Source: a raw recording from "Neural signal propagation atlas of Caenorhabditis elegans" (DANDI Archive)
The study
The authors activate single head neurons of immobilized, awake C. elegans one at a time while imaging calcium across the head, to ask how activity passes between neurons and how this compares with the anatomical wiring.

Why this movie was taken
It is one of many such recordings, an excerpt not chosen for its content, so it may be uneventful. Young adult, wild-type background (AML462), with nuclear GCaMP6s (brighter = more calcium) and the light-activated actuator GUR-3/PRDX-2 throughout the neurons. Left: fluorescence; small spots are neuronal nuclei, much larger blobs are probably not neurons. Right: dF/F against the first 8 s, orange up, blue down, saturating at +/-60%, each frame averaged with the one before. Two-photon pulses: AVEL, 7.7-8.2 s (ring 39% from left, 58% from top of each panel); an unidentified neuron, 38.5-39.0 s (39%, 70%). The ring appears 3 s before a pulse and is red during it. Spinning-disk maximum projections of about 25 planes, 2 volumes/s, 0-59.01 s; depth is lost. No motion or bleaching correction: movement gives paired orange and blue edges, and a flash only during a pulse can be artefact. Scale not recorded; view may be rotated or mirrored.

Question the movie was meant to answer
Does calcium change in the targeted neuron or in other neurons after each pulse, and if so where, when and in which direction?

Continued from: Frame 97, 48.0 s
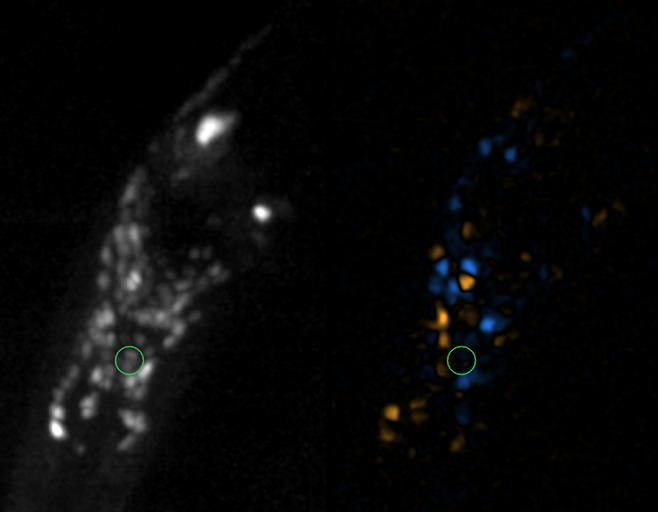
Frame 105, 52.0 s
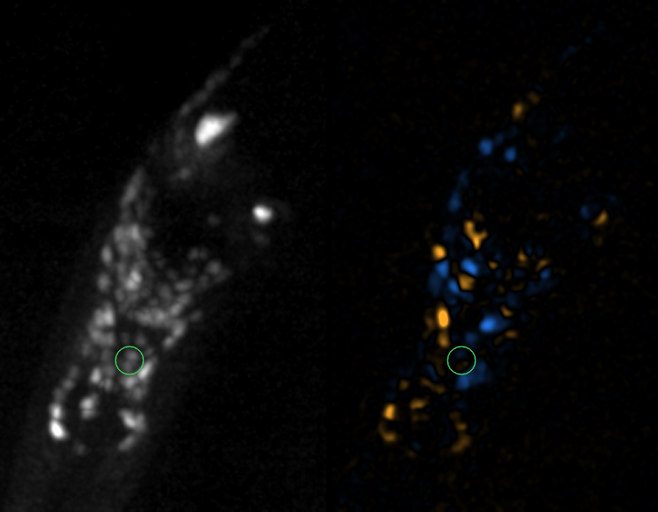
The second target remains unresponsive 13 s after its pulse: its site stays near baseline throughout, so a slow calcium rise like AVEL's now looks very unlikely. Its actuator may have been driven too weakly, or the pulse may have missed the cell.

The compact nucleus ahead of and to one side of the target stays high from 48.0 to 52.0 s, roughly 80% above baseline. It holds through a new disturbance at 51.5 s, which makes sustained calcium the most likely explanation. Because the target's own nucleus is silent, spontaneous activity is simpler than a delayed partner response, although the timing a few seconds after the pulse keeps an indirect effect of the light possible.

The 51.5 s disturbance is probably another small head shift. A branched rise appears well ahead of AVEL, at the same place as the brief rises near 12, 23.5 and 32 s, as fine rises and dips interleave through the nuclei to one side, and a weak rise beside the target vanishes. The recurrence at one spot fits the same small movement happening again. The dip behind the target broadens then, so inhibition remains unproven. AVEL shows no reactivation.

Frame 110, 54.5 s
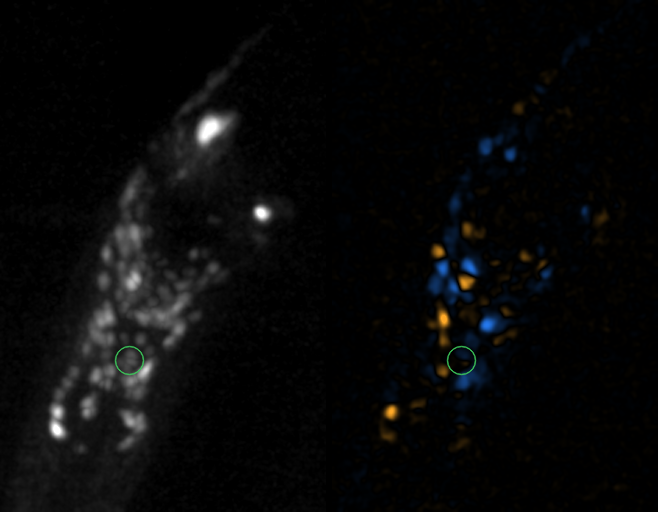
The head is settling again after the 51.5 s shift, and the second target stays near baseline almost 16 s after its pulse, with only a faint mixed trace. The branched rise well ahead of AVEL breaks up by 53.0 s, leaving a small weak patch. A loss this quick, alongside fading edges on the small anterior body, fits tissue returning toward its earlier position better than a calcium transient ending.

The compact nucleus ahead of and to one side of the target stays raised but narrows and dims slightly by 53.5-54.5 s. Calcium may be starting to clear, but the weak rises around it also rearrange, so displacement could explain this. A small rise on the same side, just behind the target, returns from 52.5 s; it was already present around 50 s and vanished only during the shift, so it is a weak, movement-sensitive signal that could be spontaneous.

The dip behind the target and the older dips persist, while AVEL shows no clear reactivation. No change here can be firmly traced to either pulse.

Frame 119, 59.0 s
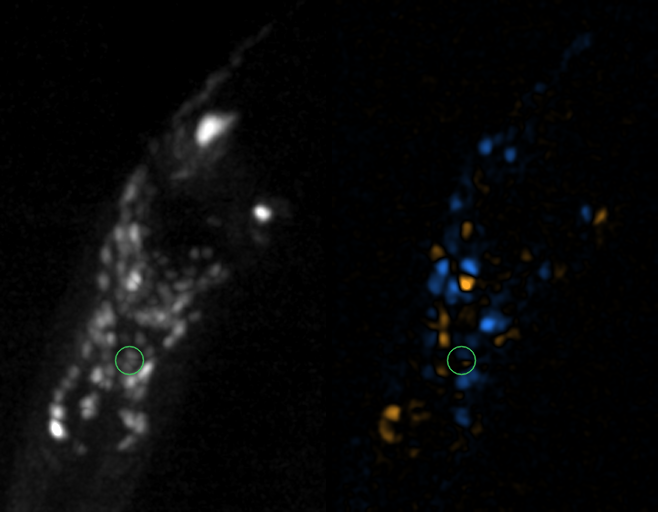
The second target never shows a calcium response after its pulse: its site stays near or slightly below baseline to the end, 20 s later, and AVEL shows no second activation.

The compact nucleus ahead of and to one side of the target loses most of its signal, but not smoothly. It dims at 56.0 s, recovers by 57.0 s, then weakens to a faint trace by 59.0 s. The far-posterior signal also softens at 56.0 s and recovers, so small head shifts cause the flicker. Averaged over these shifts, however, the nucleus falls from about +80% at 52 s to +40% near 58 s, after roughly 10 s on a plateau, so calcium clearance after a real elevation is likely.

The nucleus just ahead of AVEL's site is brightest now, about 50% above baseline, while the one ahead of it stays about 50% below. Each has changed in its own place over tens of seconds, so this is probably slow activity in two cells rather than one sliding.

Overall, AVEL's elevation from about 12 to 28 s is the only convincing calcium change at a target. Its delay matches that of targets in other worms of the dataset, so it was probably evoked, though a spontaneous state is not excluded. Other nuclei rose or fell for tens of seconds, but no partner excitation or inhibition is established.

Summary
The head neurons of this worm signal to each other through synapses, gap junctions and neuropeptides. When a neuron depolarizes, calcium enters and reaches the nucleus, where GCaMP6s reports it slowly. Light acting through GUR-3/PRDX-2 was meant to depolarize one chosen neuron at a time.

Before the first pulse, calcium lay near baseline apart from weak fluctuations. AVEL showed nothing sustained just after its pulse (7.7-8.2 s). Its nucleus climbed from about 11.5-12 s, doubled by 15 s, stayed roughly 60-90% up to 22 s, declined from 25.5 s and was faint by 29 s. It later drifted to about 25% below its start. The second target had only a weak trace around its pulse (38.5-39.0 s), probably mostly stray light, and stayed near baseline afterwards.

Small head shifts, notably near 12, 16, 23, 32, 36 and 51.5 s, changed many nuclei briefly at once. Separately, several nuclei brightened or dimmed smoothly over tens of seconds, in place, which displacement does not explain well.

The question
Partly. AVEL's calcium rose, beginning about 4 s after its pulse; the 18.0 s frame shows the compact rise and the 32.0 s frame only a weak remainder. It was the strongest riser in the head then, and four identified targets in three other worms of this dataset rose after similar delays of 3.5-5 s. It was therefore probably evoked, although AVE also fluctuates spontaneously with AVA [PMC12124738] and one event cannot exclude that. The second target showed no convincing response: the weak signal at 39.5 s coincided with field-wide haze, and its site was near baseline at 59.0 s. Elsewhere, a bright nucleus just ahead of AVEL began to dim about when AVEL began to rise, but stayed about half as bright long after AVEL recovered. A compact nucleus ahead of the second target rose from about 42.5 s to roughly +80% by 48.0 s, then faded. Either could be a partner, but each is a single event. No excitation or inhibition of a partner is established, and small responses could be hidden.

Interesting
1. AVEL's signal stayed high for over 10 s after a half-second pulse, then fell within about 3-4 s. This could reflect slow actuator signalling or a switch-like backward-command state. I am confident of the elevation and fairly confident that it was evoked, but not of what sustained it. Repeated and sham pulses, and worms lacking the actuator, would test this.

2. Six of 54 measured nuclei, including two in the sparse anterior group, lost about 35-60% of their signal by the end, while about two thirds stayed within 20%. The falls were gradual, had different onsets and mostly lacked steps at head shifts, so uniform bleaching or movement is unlikely; calcium probably fell, perhaps through a change of brain state or adaptation to imaging light. Confidence is moderate. A calcium-insensitive nuclear marker and varied light dose would separate these.

3. Just ahead of AVEL's site, a bright nucleus at 0.0 s faded while another slightly farther back became the brightest by 59.0 s. The first had lost about 40% before the second began to rise near 23 s, and neighbours moved far less than the distance between them, so these are probably two cells changing in turn. Confidence is moderate because depth is lost. Tracking identified nuclei in three dimensions would decide.

